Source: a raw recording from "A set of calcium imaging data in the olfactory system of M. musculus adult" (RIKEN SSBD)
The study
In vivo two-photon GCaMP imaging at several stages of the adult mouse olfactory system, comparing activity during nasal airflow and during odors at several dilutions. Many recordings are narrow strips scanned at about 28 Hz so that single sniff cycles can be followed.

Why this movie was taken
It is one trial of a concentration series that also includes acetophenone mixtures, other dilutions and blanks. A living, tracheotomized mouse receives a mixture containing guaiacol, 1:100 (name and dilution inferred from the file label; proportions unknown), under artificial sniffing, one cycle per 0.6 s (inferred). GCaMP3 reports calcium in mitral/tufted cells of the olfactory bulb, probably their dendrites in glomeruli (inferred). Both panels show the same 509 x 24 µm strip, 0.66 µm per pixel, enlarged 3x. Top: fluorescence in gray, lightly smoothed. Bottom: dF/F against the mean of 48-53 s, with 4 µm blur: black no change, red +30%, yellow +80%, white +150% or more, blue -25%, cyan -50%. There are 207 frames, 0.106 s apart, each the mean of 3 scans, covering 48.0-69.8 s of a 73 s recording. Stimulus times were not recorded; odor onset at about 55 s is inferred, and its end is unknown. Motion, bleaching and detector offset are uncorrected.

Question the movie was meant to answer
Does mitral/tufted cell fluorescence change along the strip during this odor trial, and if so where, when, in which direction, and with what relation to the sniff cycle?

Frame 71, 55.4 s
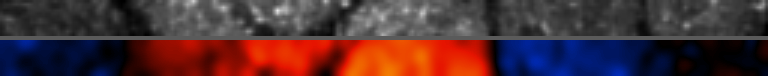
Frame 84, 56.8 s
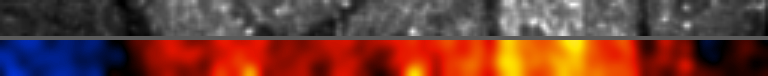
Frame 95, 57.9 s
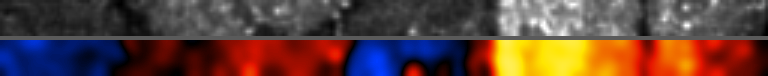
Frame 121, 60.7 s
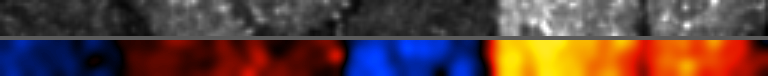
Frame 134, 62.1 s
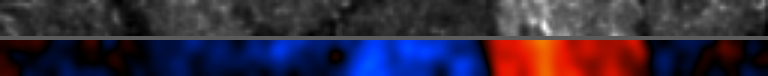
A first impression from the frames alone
A small process at the glomerular border stays active through the odor although the domain beside it is silenced. Seen: the spot stands out from about 57.9 s, after the first responder falls below baseline. It stays clearly above the inner part in the sampled frames through about 61.0 s, weakens at 61.7 s and is near baseline by 62.1 s. Its time course follows the odor period and the far-side neighbour's excitation rather than the burst of the domain it touches. Known: juxtaglomerular cells, including external tufted cells, lie at glomerular borders. Inference: this could be a tufted-cell body or dendrite that belongs to another glomerulus, or to the inner part with a stronger response. Its sustained firing is compatible with driving local inhibition of the first responder, but nothing here tests that.

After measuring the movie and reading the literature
Tiny spot between glomeruli lights up late
In one mouse, a single spot about 4-5 micrometres wide between two odor-processing units of the smell centre lit up 1.6-2.0 seconds into the odor in 2 of 2 strong-odor trials, but was not seen in 2 of 2 weak trials or 1 of 1 blank, where a small change in depth cannot be ruled out.

In one mouse, one small spot in the dark gap between two glomerular domains brightens late in the odor. This was seen in 2 of 2 strong-odor trials, 0 of 2 weak trials and 0 of 1 blank.

What could not be tested comes first. There is no z-stack, tracing, cell marker, repeat of a condition or second animal. Axial motion cannot be measured. Cell type, parent glomerulus and any effect on the neighbour are therefore inference.

The spot itself is secure. It is about 4.6 um wide, dim at rest, about +235% at 59-61.2 s, and back below baseline after 62 s. It is in the gray frames and survives five background choices. Its localised contrast is 0.141 and 0.137 in the two trials, against nulls of about 0.01. The averaging of three scans, smoothing and enlargement blur its size and limit timing to about 0.1 s, but would not create one site with its own time course. The dF/F panel can exaggerate a dim site; the raw brightness shows the rise too.

It does not follow the inner part on its left. It lags that neuropil by 122-202 ms in each sniff, with intervals excluding zero throughout, and a scaled copy explains only 28-30% of it. None of 398 inner tiles over two trials builds up as it does. It does not share the first responder's burst. Its late excitation resembles domains over 100 um away (correlations 0.86-0.94), but it copies neither: their onsets differ by 0.4-0.8 s, and the phase difference from the far domain changes with background choice. It rises as the neighbouring domain falls below baseline in one trial, but clearly before that in the other.

An in-focus spot at 30% strength would have been detected in both weak trials. Poorer landmark match there (0.85-0.91 against 0.95) leaves a focus difference possible, so a concentration threshold is suggested, not shown.

The likeliest reading (about 70%) is a labelled process or small cell profile of a glomerulus outside the plane or strip. An unusual sister cell of the inner glomerulus is the main rival (about 18%). The idea that it drives its neighbour's silencing is untested and not needed on what is visible: the neighbour is suppressed 40% and 17% in weak trials without it.

The source paper could not be read. The nearest paper opened, PMC3578271, reports border cells, recruitment by concentration and occasional cells whose glomerulus may be out of frame. What is left is a late, sniff-locked build-up in one border spot: a new case of a known kind.

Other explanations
1. Sister M/T cell of the inner glomerulus with unusual dynamics, about 18%. For: sister tufted cells differ in timing (PMC6597857, PMC5890244); the spot touches inner neuropil. Against: 0 of 398 tiles over two trials show the build-up; but one cell's fine tuft could be averaged away, so not excluded.
2. First-responder member that escapes inhibition, about 5%. Against: no burst with it, 2 of 2 trials.
3. Focus or lateral motion exposing a static object, about 4%. Against: no lateral shift of note, dim at baseline, surround does not change alike, own sniff phase, same time course in 2 trials. Axial motion cannot be measured.
4. Processing artefact, <3%. Present raw and with all five backgrounds.
5. The spot drives the domain's silencing: causality untested. Not needed on what is visible: the domain is suppressed -40% and -17% in 2 of 2 weak trials without it, unless it was out of plane.
Absence test: an in-focus spot at 30% of the strong-trial amplitude would give contrast 0.025 (Acp 1:8100), 0.030 (Gua 1:2700) against 99% nulls of 0.014, 0.009; observed -0.005, -0.004. In the blank about 0.03 is only the null limit, so 50% would be needed. The injection assumes the same focus. Local landmark correlation is 0.91, 0.85 and 0.85, against 0.95 in the repeat, so out-of-focus loss is a live alternative to a concentration threshold.

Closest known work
Nearest: PMC3578271 (Homma 2013; opened, passages). Juxtaglomerular neurons lie in narrow shells (about 80% within 20 um of the glomerulus sharing their specificity), higher concentration recruits more cells, and the few distant ones may belong to glomeruli outside the frame. Same: border position, recruitment at high concentration, parent possibly out of frame. Differs: dye-loaded somata of all types. Left as new: the 1.6-2.0 s late, sniff-locked build-up of one M/T-labelled border spot in two strong odors.
PMC6597857 (opened, passages): sister tufted cells differ in inhalation-linked latency (SD 45 ms). Same: sniff-phase diversity. Differs: somata, inhalation-triggered averages, not seconds-late recruitment.
PMC5890244 (opened, passages): sister M/T cells have diverse, concentration-dependent responses. Differs: recordings of M72 units, no border imaging.
PMC4219419 (opened, passages): external tufted cells lie in the deep glomerular layer; tufted cells respond consistently at lower concentrations than the other types, which counts against a tufted cell with a high threshold.
PMC11908152 (opened, passages): excitation and suppression of M/T glomeruli across concentrations. Same: surrounding pattern. Differs: no single processes.
Search results only: PMC8059884, PMC12044044.

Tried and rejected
Rejected: scaled inner trace (R2 0.28-0.30); far or far2 alone as full account; lateral motion; saturation; choice of background (five tried); first-responder membership.
Not supported: spot as visible requirement for the domain's silencing. Withdrawn from my first draft: 'within 30 ms of the far domain' (true only after left-side subtraction) and 'just as the neighbour goes silent' (1 of 2 trials).
Not possible: axial motion, 28 Hz traces, intermediate dilutions, repeats, other mice.
Weak-trial left-subtracted values (z -2.7 to -4.2) and correlations (-0.86 with inner) reverse or shrink with other backgrounds (-0.044 to +0.017) and are not read as inhibition.

